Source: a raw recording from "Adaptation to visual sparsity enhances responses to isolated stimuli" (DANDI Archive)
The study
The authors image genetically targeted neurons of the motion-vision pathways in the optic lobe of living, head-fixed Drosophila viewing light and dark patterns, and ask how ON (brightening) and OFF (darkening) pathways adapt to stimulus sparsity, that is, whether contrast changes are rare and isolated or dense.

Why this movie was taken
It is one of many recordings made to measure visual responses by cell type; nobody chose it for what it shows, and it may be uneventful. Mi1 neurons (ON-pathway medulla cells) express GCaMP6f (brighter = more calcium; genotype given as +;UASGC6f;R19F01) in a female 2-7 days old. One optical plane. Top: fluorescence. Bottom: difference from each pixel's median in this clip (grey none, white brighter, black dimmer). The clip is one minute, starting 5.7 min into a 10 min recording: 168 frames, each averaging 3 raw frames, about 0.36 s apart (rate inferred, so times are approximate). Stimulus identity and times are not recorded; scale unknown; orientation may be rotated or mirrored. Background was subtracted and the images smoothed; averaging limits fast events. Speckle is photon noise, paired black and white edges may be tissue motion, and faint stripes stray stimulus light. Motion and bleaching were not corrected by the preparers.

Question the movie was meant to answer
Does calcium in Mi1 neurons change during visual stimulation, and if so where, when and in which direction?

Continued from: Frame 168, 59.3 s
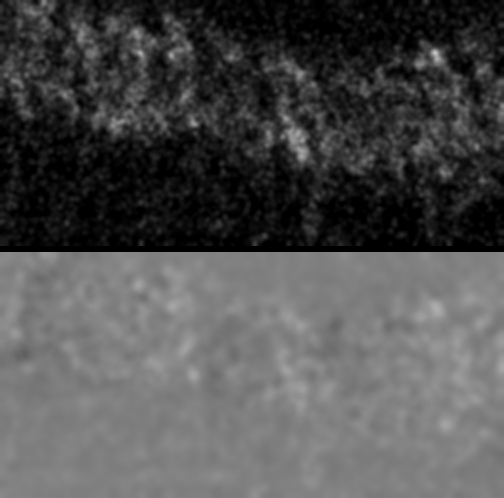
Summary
Mi1 neurons carry brightening signals through the medulla to T4, roughly one cell per column. Light silences L1 and, through glutamatergic and GABAergic pathways, Mi1 depolarizes and calcium enters (PMC6845231). Here GCaMP6f showed three patterns. In local responses, one or a few columns rose, often at both edges of the band and along a neurite (4.6-6.7, 14.2, 17.8, 22.0, 34.8, 46.1, 48.3 s), so whole cells probably depolarized. In shared responses, arbors and neurites across the band rose together near 11.7, 15.6, 16.7, 18.5, 25.2, 40.8 and 55.7 s, with a broad but incomplete rise at 54.0 s. Most cleared within about a second, though some columns stayed raised longer (25.6, 56.1-56.8 s). Third, the level between bouts changed: it was low before 40 s, lowest near 28-31 s across every column, then about one and a half times that low level after 42 s, most near mid-band. A mid-band arbor fell below its own earlier level after the first shared rise and recovered repeatedly. Local then wide brightening, followed by a more active or brighter period, could explain this.

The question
Partly. Mi1 calcium clearly changed, mainly upward: locally at 4.6, 22.0 and 48.3 s, and across the band at 11.7, 15.3-15.6, 16.7, 18.5, 25.2, 40.8 and 55.4-55.7 s, by 70-150% of its usual level. Rises occurred in arbors and neurites, in place and without dark partners, which argues against movement. After shared rises the band returned to its previous quiet level without undershoot; deeper dips were largest in a mid-band arbor (13.8, 19.5-20.2, 29-31 s), and slight tissue shifts could contribute. In three other flies of this study, band-wide Mi1 rises followed closely matching time courses (correlations 0.71-0.90), so such rises are probably stimulus-locked there. Visual drive is therefore probable here too, but without stimulus times the movie cannot show that light caused any event, separate ON from OFF responses, or test adaptation to sparsity.

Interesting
1. Some shared rises followed a local response (10.6 to 11.7 s; 14.2 to 15.3 s; 17.8 to 18.5 s), but the third did not. This could reflect the stimulus sequence or coupling between columns. Confidence that the order is real is fairly high; that it is causal, low. Aligning responses to stimulus frames, then stimulating single columns, would separate these.

2. Calcium between bouts rose by about half after 42 s, and the mid-band arbor, fluorescent even when low, roughly doubled. Mi1 may hold tonic calcium that luminance, stimulus density or arousal sets. Confidence in the change is high; that it is calcium and not focus, moderate. Long dark, grey and bright periods, with walking recorded and a calcium-insensitive marker imaged, would test it. Removing GluClα from Mi1 alone leaves ON responses intact (PMC6845231), so silencing L1 output is a better test of inhibition.

3. Columns changed rank between shared rises: end columns nearly tripled at 25.2 s but rose modestly at 40.8 s. Local contrast or recent activity could set each column's gain. Confidence is fairly high that ranking changes, low on the cause. Repeated identical full-field flashes with varied preceding history, after receptive-field mapping and motion correction, would distinguish them.

